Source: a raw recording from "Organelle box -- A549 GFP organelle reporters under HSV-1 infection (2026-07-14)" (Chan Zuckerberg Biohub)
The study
Live A549 human lung adenocarcinoma cells, each well carrying one GFP-tagged organelle marker, are left uninfected or infected with mCherry-tagged herpes simplex virus 1 (HSV-1) at MOI 3, and imaged on a spinning-disk confocal every 3 hours.

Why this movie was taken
It is one uninfected control field (well B3) from a systematic collection of 18 control and 32 infected fields with this marker; nobody chose it for what it shows. Top left: GFP, labelled ATG101 (autophagosome formation sites) by the archive. That name is doubtful: the pattern matches EDC4 (P-bodies) on other plates, so two lines may have been swapped. Top right: label-free phase, one plane. Bottom left: the virus's mCherry channel, one plane; no virus was added to this well. Bottom right: Hoechst (DNA), one plane. Seven frames, at 0, 3, 6, 9, 12, 15 and 18 h after virus was added to the infected wells; 0.351 µm per pixel. GFP is a maximum projection that may not span the cells' whole depth. Fluorescence is shown with gamma 0.7 and fixed contrast; the brightest parts can saturate. Bleaching, drift and focus are uncorrected. Cells can move, divide or detach unseen between frames.

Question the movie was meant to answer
Without virus, how do the GFP marker's pattern, the cells and their nuclei look over 18 h, as a baseline for the infected wells?

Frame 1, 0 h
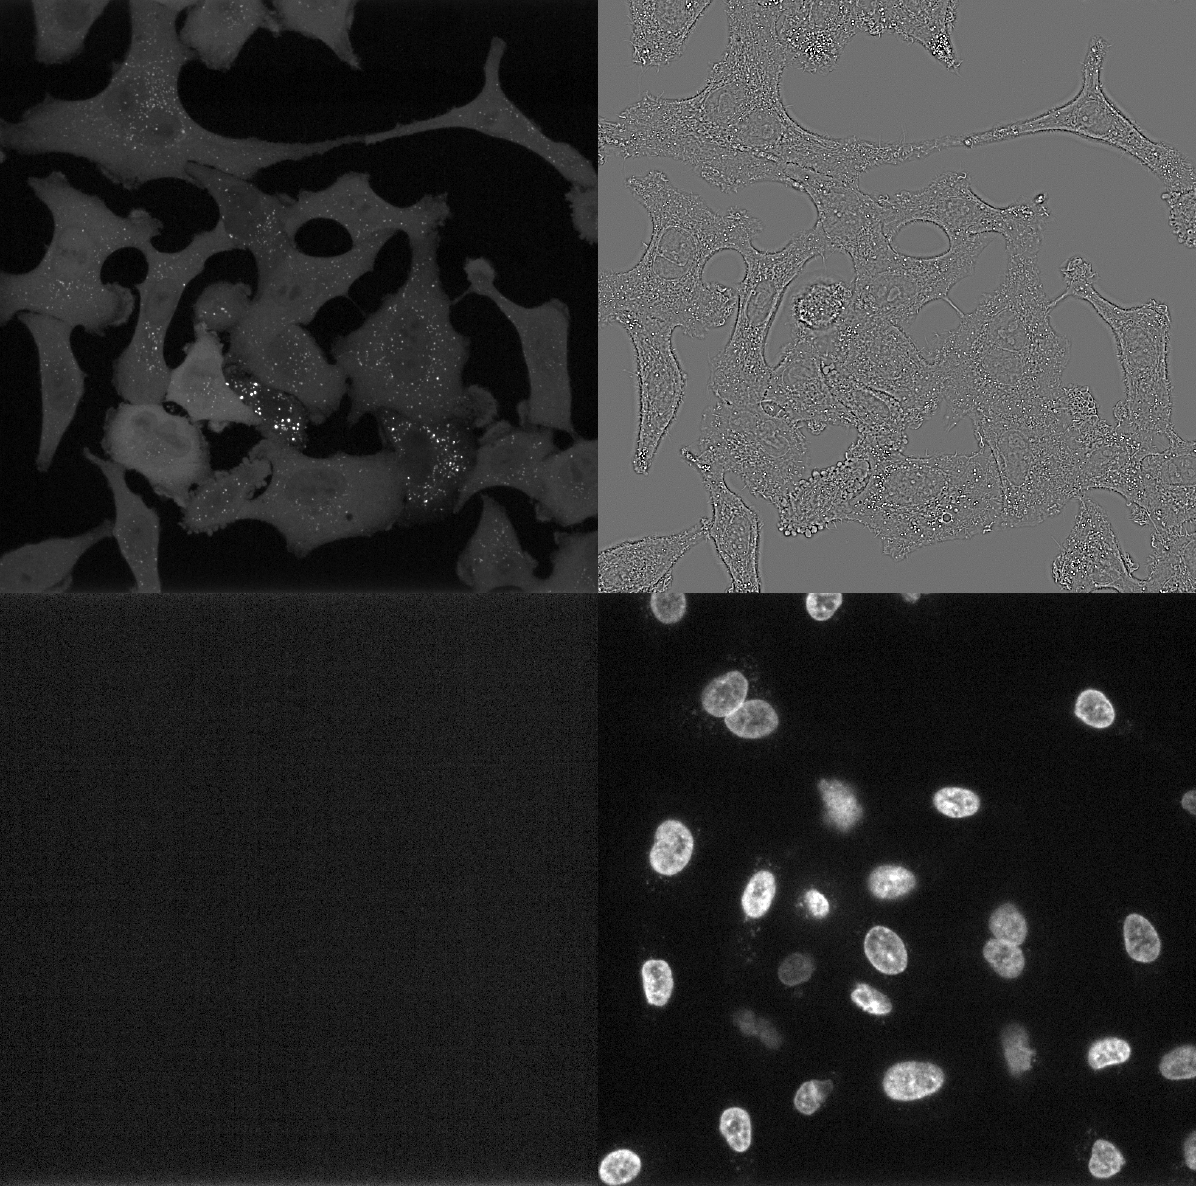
These are A549 lung adenocarcinoma cells, an epithelial-derived line that spreads, migrates and divides on the dish. Their GFP marker is shared between a diffuse cytoplasmic pool and small puncta, roughly 20 clear ones per cell. If it is ATG101, part of the ULK1 complex that starts autophagy, puncta would mark autophagosome formation sites, usually few in fed cells. If it is EDC4, a scaffold of the mRNA-decapping machinery, they would be P-bodies, condensates that well-fed cells keep constitutively, though 3 to 9 per cell is typical (PMC3534667). The many dots at rest lean toward P-bodies, perhaps swollen in number by the tagged protein or by stress, but do not settle the identity. HSV-1 remodels both autophagy and host mRNA decay, so this well supplies the uninfected baseline.

At the start, the cells cover about 55% of the field and are mostly well spread, joined in a loose network, and the mCherry channel holds only background. Most nuclei are smooth ovals with textured chromatin. Two close pairs, at least one apparently within a single large cell, suggest binucleate cells. The population is already uneven: two nearby cells carry large, bright puncta over a dim cytosol, perhaps from stress, marker clustering or autofluorescent lysosomes. One cell has rounded up over a small, compact nucleus while keeping its GFP and a smooth outline, so it may be poorly attached or leaving mitosis; early death is possible but not shown. A few dim or ragged nuclei may be damaged, or simply out of the single Hoechst plane.

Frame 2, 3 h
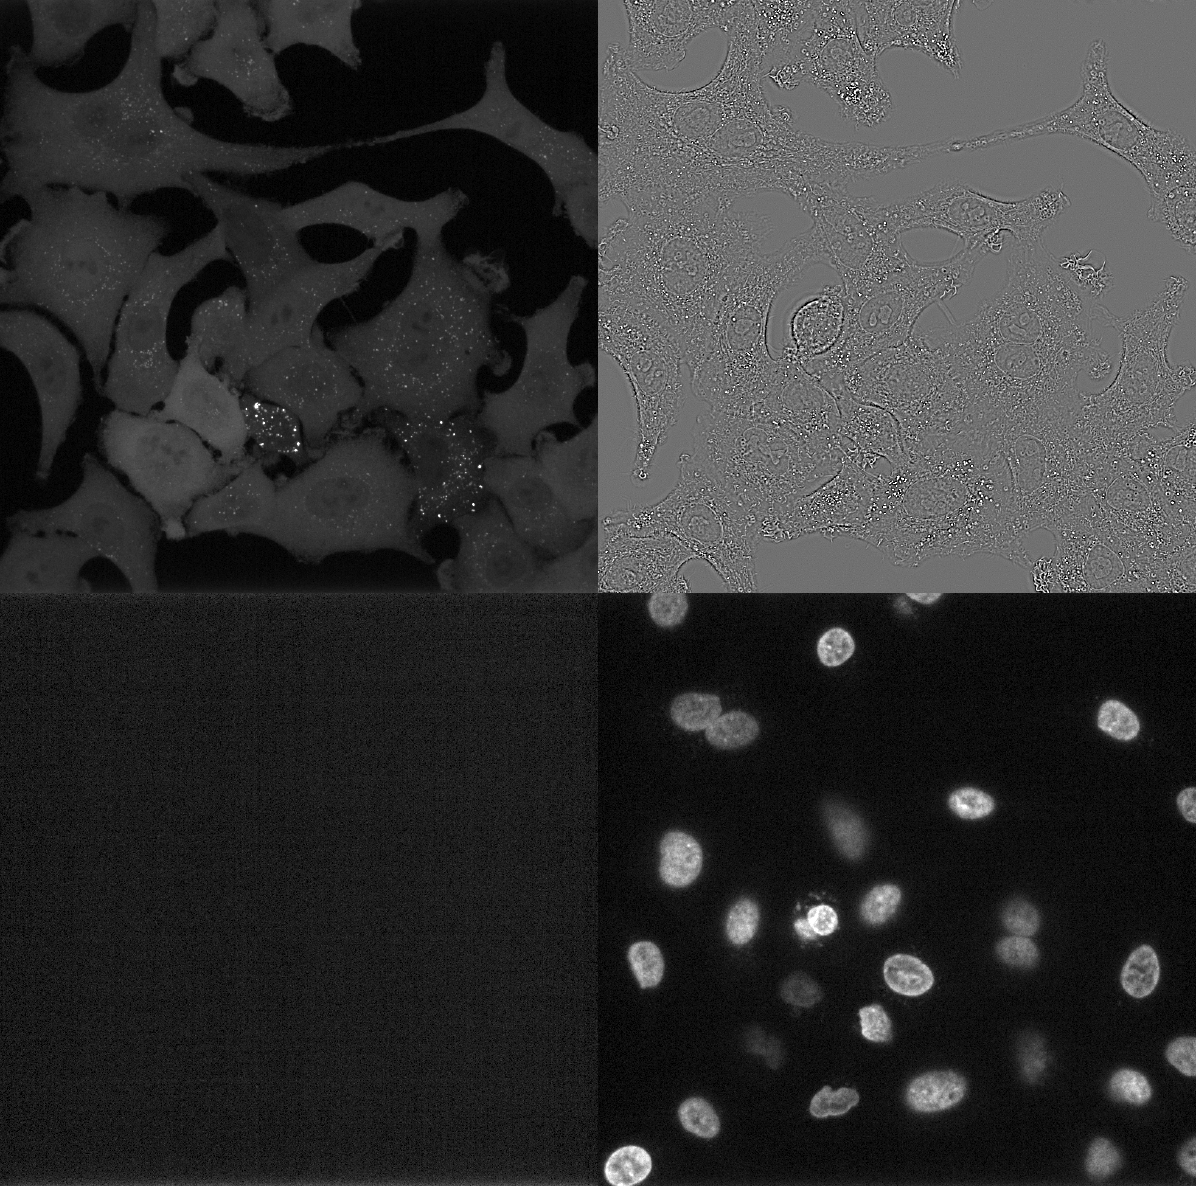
Uninfected cells are migrating and spreading, and their cover of the dish rises from about 55% to 67%. Several flatten into gaps, notably on the left, so contacts between neighbours become closer. One cell near the top has carried its nucleus roughly 16 µm toward the group. On the right, a spindly cell has lost its long arm and extended elsewhere; the ragged, weakly GFP-positive piece left behind is probably a torn-off trailing process. Both close nuclear pairs moved together, strengthening the binucleate reading, and no cell is clearly dividing.

The rounded cell is still round after 3 h. A second DNA body now lies beside its small, bright nucleus, probably brought into the Hoechst plane as the cell shifted. Both are compact but the one in focus is smooth-rimmed and textured, so a bilobed or binucleate, poorly attached cell fits at least as well as apoptotic fragmentation; the scattered specks around it do not decide.

Most cells keep small puncta, but fewer stand out: in ordinary cells their density roughly halves while the diffuse pool dims by only about 13%. Spreading dilutes the puncta somewhat, and bleaching should dim both pools alike, so some marker has probably left the puncta, perhaps as cells recover from handling; focus could add to it. Of the two cells with large puncta, one has contracted into a compact shape while the other stays spread, perhaps from stress in the first.

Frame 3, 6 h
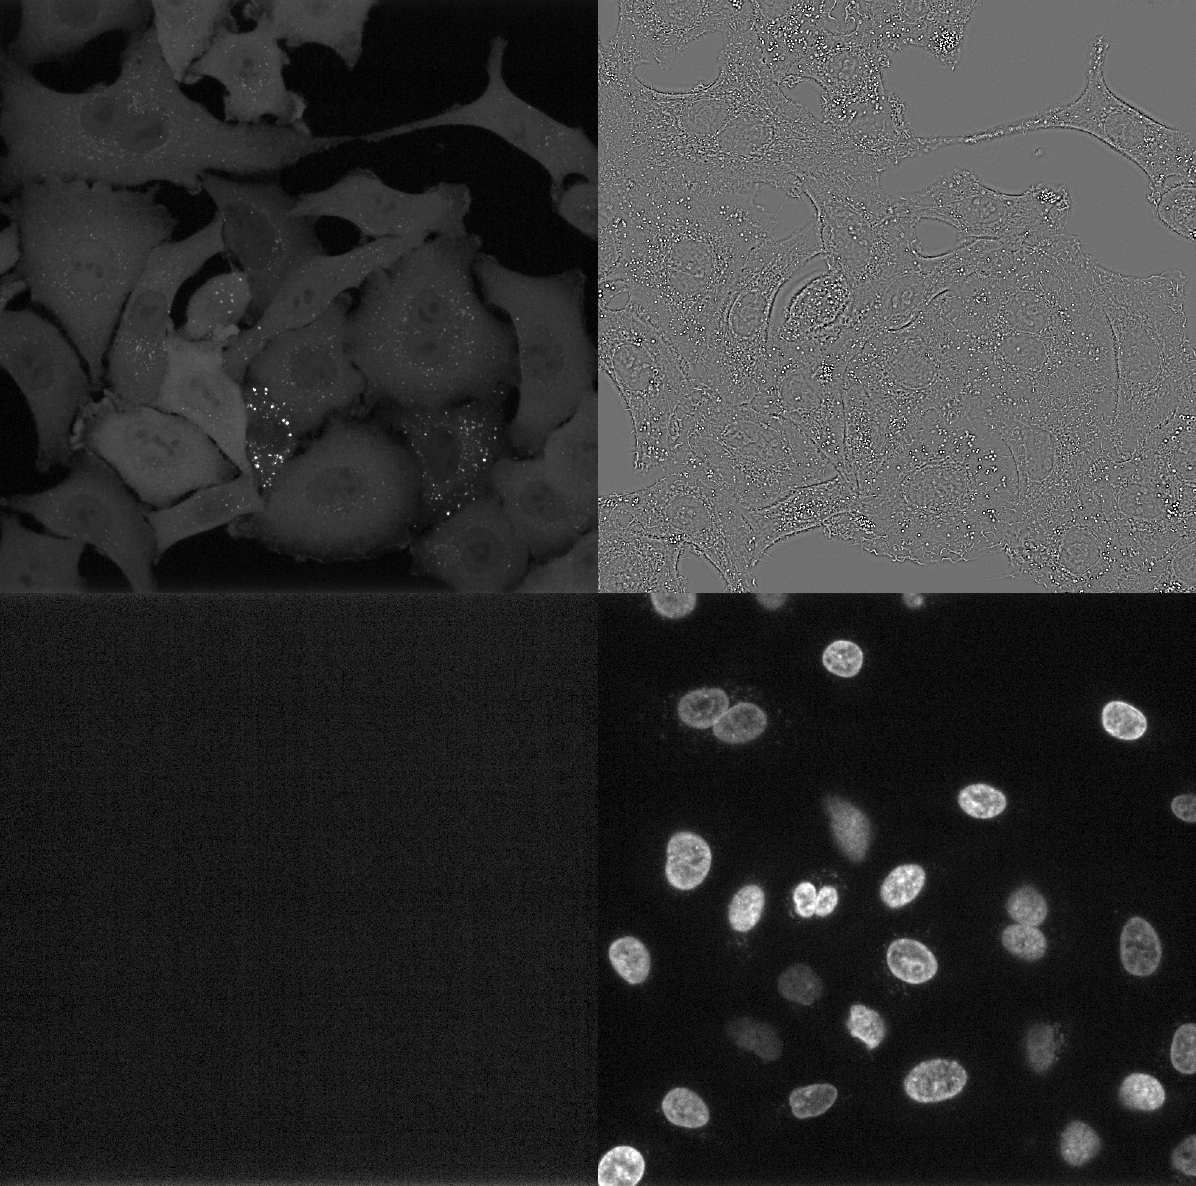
The uninfected cells keep spreading and closing gaps without a visible division, and now cover about 75% of the field. On the right, the formerly spindly cell has flattened against its large binucleate neighbour, and its nucleus has widened, pressed flatter as the cell spreads or growing before division. The shed fragment nearby is gone, whether covered, engulfed or washed away.

The contracted cell with large puncta has stretched out again between its neighbours, so its compaction was reversible, not a commitment to death. Its puncta remain large, as do those of the other such cell. Elsewhere clear small puncta thin out again, to about half their 3 h density, while the diffuse pool holds steady. Steady bleaching would have dimmed both, so the puncta are more likely dissolving or being spread thin, with some loss to focus possible.

The rounded cell now shows two similarly sized, compact, textured DNA bodies and still holds GFP. Similar faint Hoechst specks surround several healthy nuclei, probably mitochondrial DNA or dye in lysosomes, so the specks beside this cell are not evidence of fragmentation; a bilobed or binucleate, poorly attached cell is the better reading. Two nuclei that were ragged now look smooth and oval, arguing against lasting damage there.

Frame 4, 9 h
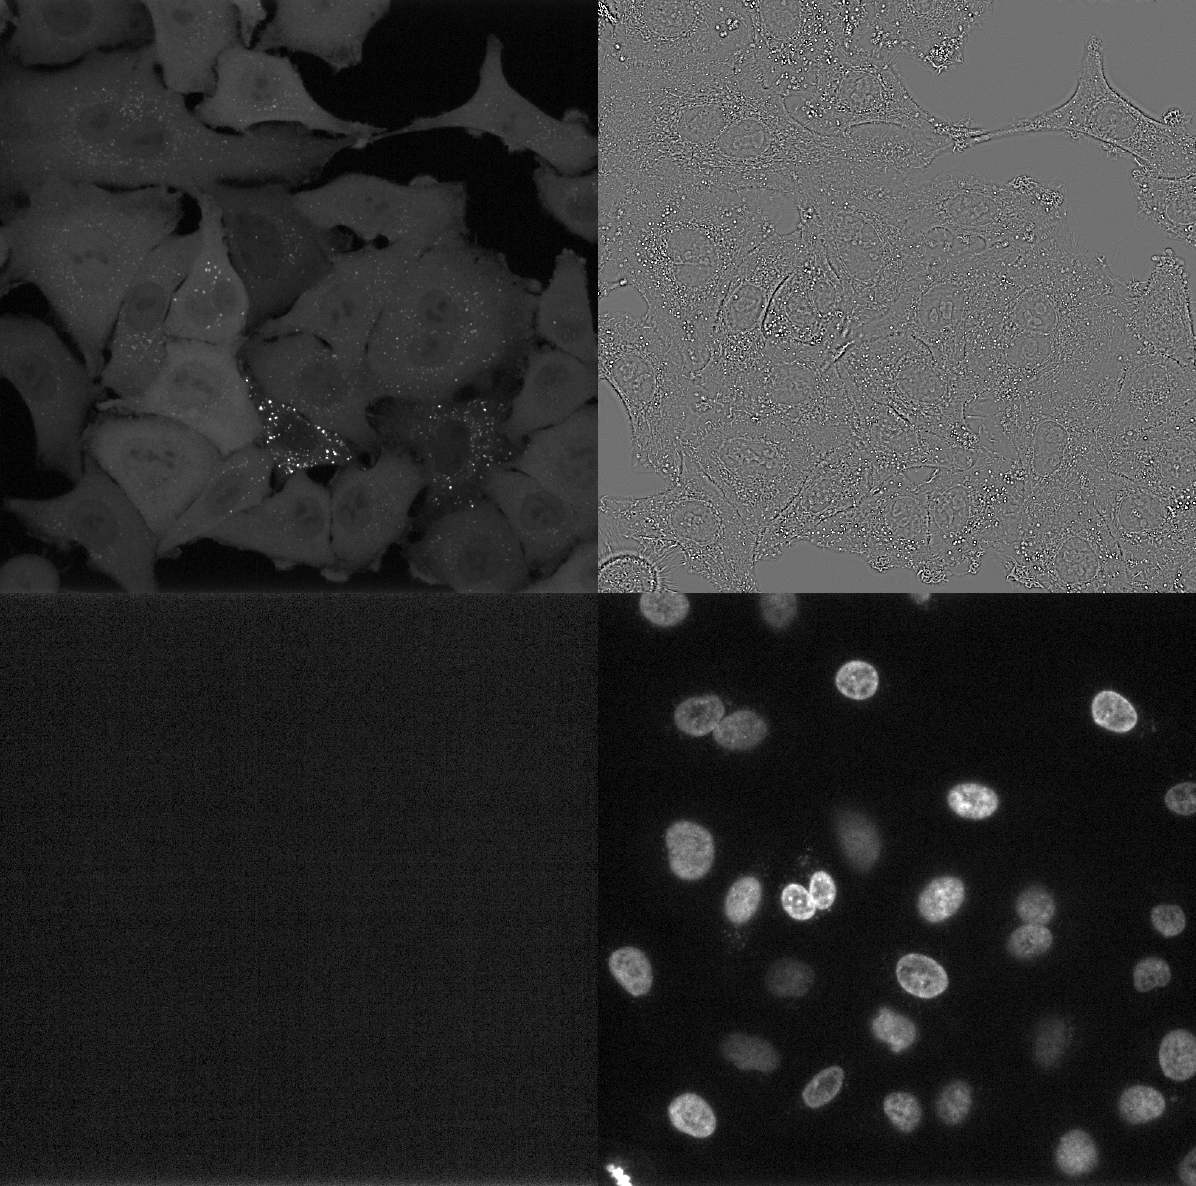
The uninfected population is cycling: this interval gives the first clear evidence of division in this field. Below the cells with large puncta, one big nucleus has been replaced by two smaller ones in adjacent, flattened cells. The same has happened to the elongated nucleus at the right margin. Both mitoses ran, and the daughters respread, within the 3 h gap. At the lower left edge, another cell has rounded up, with its DNA condensed into a bright bar, probably a metaphase plate. Its GFP looks diffuse; P-bodies, including their EDC4, disperse in mitosis (PMC3534667) and autophagosome formation is repressed then (PMC7138195), so this does not identify the marker.

The long-rounded cell has reattached and spread into a tapered shape. Its two DNA bodies have enlarged and kept textured chromatin, so it is alive and probably binucleate, perhaps after failed cytokinesis, or has a bilobed nucleus.

The contracted cell with large puncta has spread further without losing them, so they are compatible with survival and movement. In the other cells the small puncta hold at about their 6 h density.

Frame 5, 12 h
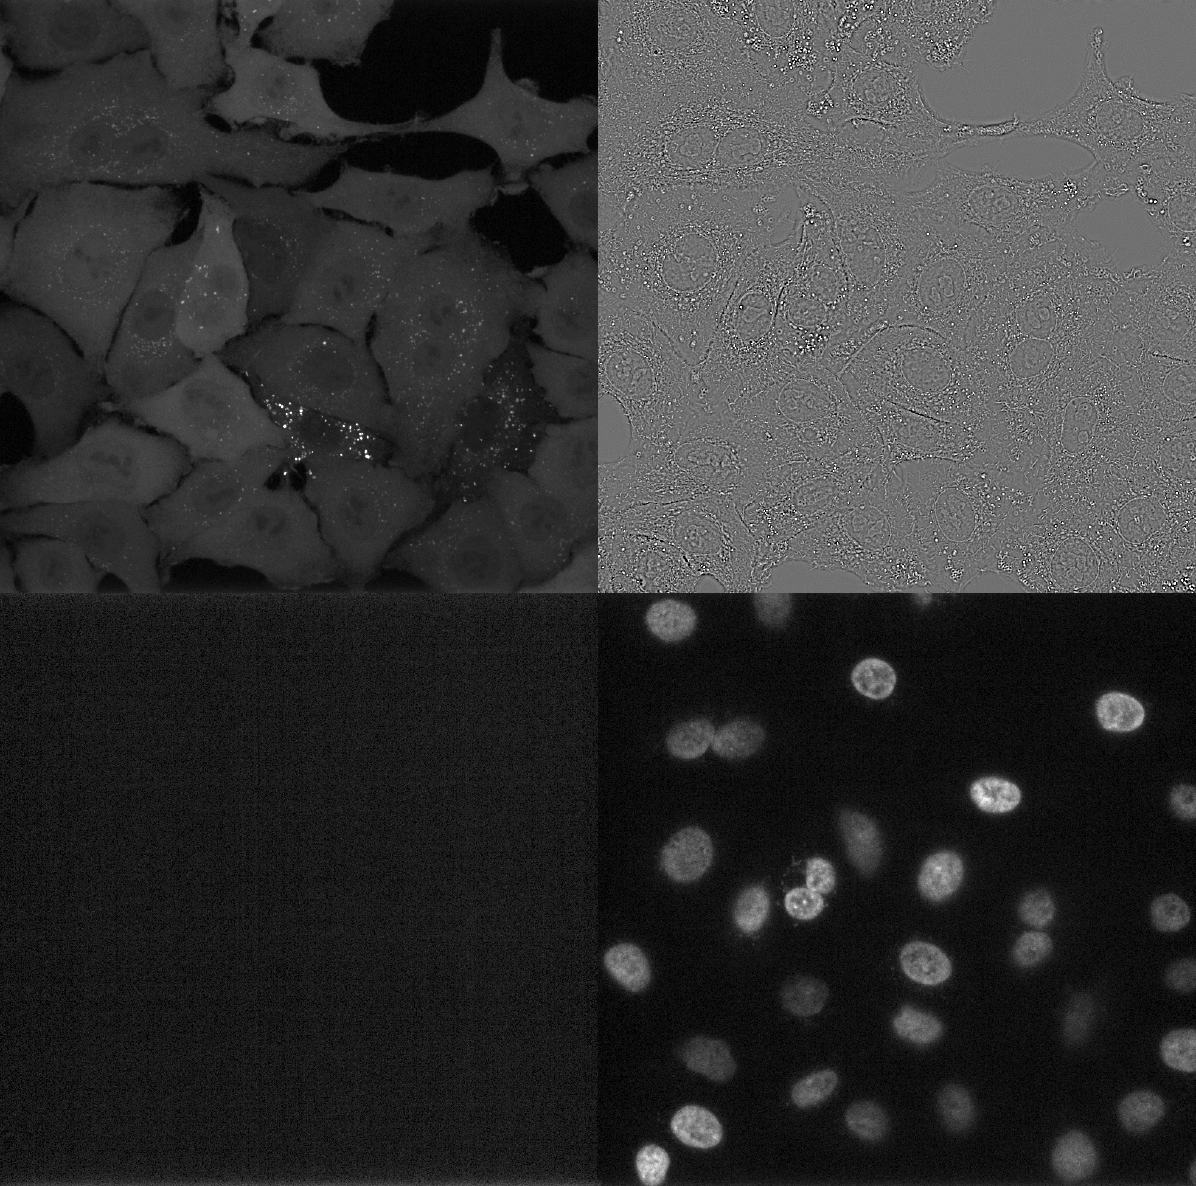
The mitotic cell at the lower left has left mitosis within 3 h: its metaphase plate is gone, and a flattened cell with a small, bright, smooth nucleus sits there, which supports the metaphase reading. Only one likely daughter is visible, so its sister may lie beyond the field edge. The daughters below the large-puncta cells have moved apart, their nuclei going from roughly 18 to 32 µm, as each spreads and widens the sheet, which now covers about 87% of the field.

The once-rounded cell keeps flattening. Its two nuclei still touch inside what looks like one cell body, consistent with lasting binucleation. Toward the upper right, a cell has extended to meet its neighbour, enclosing part of the open space.

The first large-puncta cell has elongated beneath its neighbour. Its nucleus keeps the same size; its smoother outline probably reflects a softer Hoechst focus in this frame. Both such cells keep bright puncta, and small puncta persist in most others. No new death is evident, and mCherry remains at background, as expected without virus.

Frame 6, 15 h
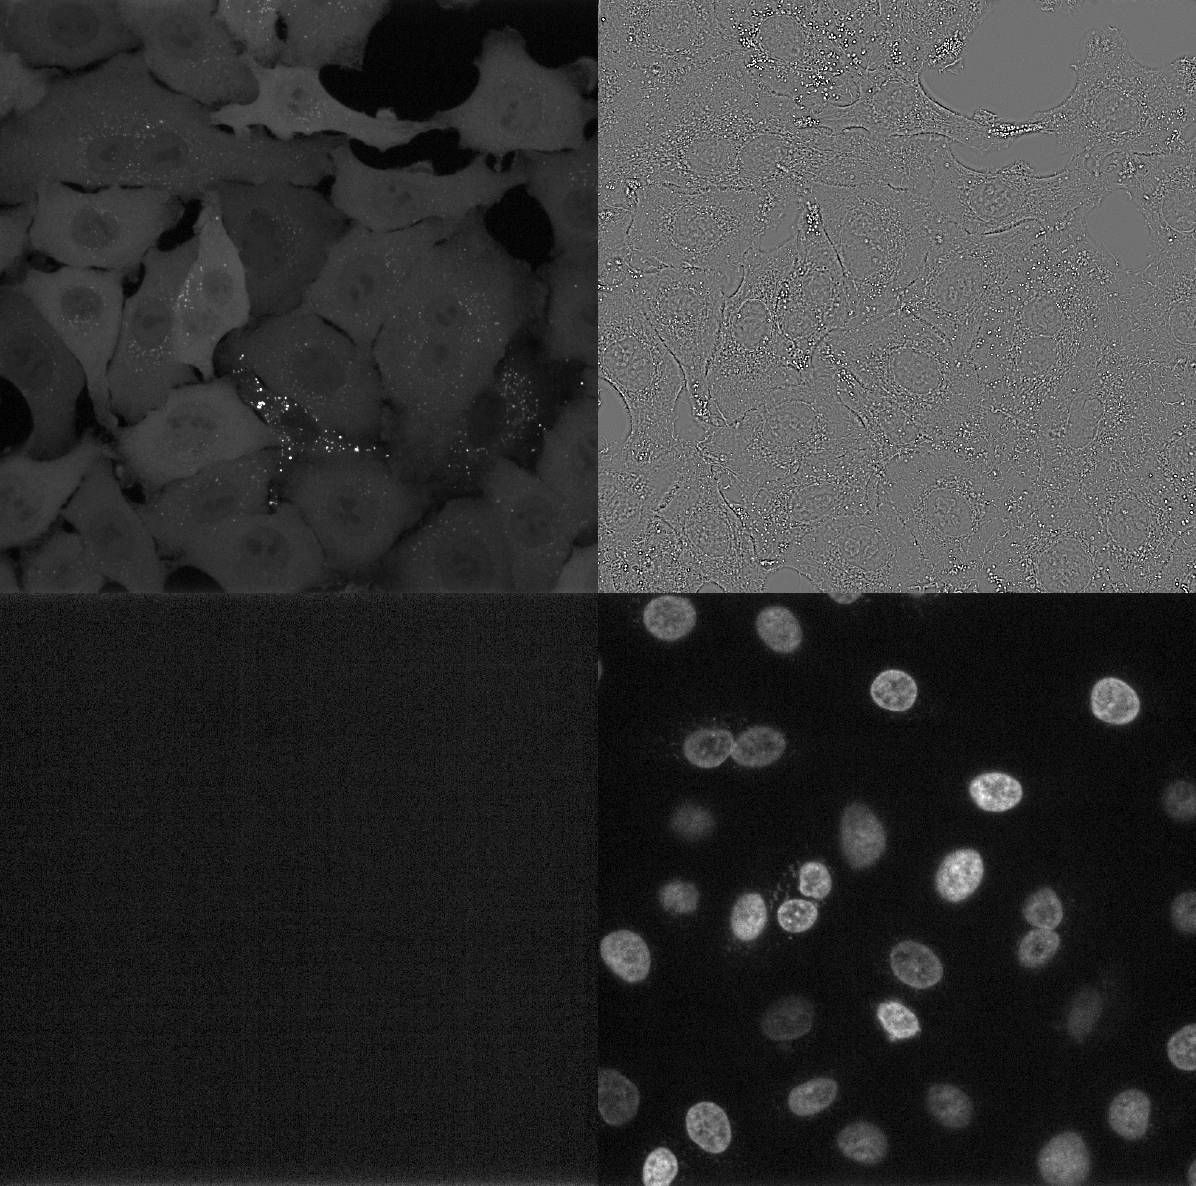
The uninfected cells keep proliferating. The large spread cell left of the binucleate, once-rounded cell has divided: its single big nucleus has been replaced by two smaller, dimmer ones about 27 µm apart. Each sits in its own flattened cell, so mitosis and respreading again fitted within 3 h. The lower daughter already shows small puncta beside its nucleus. P-bodies re-form as daughters separate (PMC3534667) and autophagosome synthesis resumes after division (PMC7138195), so the identity stays open.

Migration continues to fill space. Toward the lower left, a bright cell has crawled about 35 µm in 3 h, roughly 12 µm per hour, separating from its equally bright neighbour and reaching the field edge. At the upper right, one cell has replaced its thin upward spike with a broad front, and the enclosed gaps nearby have shrunk.

The first large-puncta cell has narrowed between its neighbours, and its nucleus looks sharper, brighter and angular but has not shrunk. Squeezing by those neighbours, or a return to better focus, explains this more easily than chromatin condensation.

The once-rounded cell's two nuclei have drawn slightly apart, with no clear boundary between them, so binucleation remains likely. mCherry stays at background.

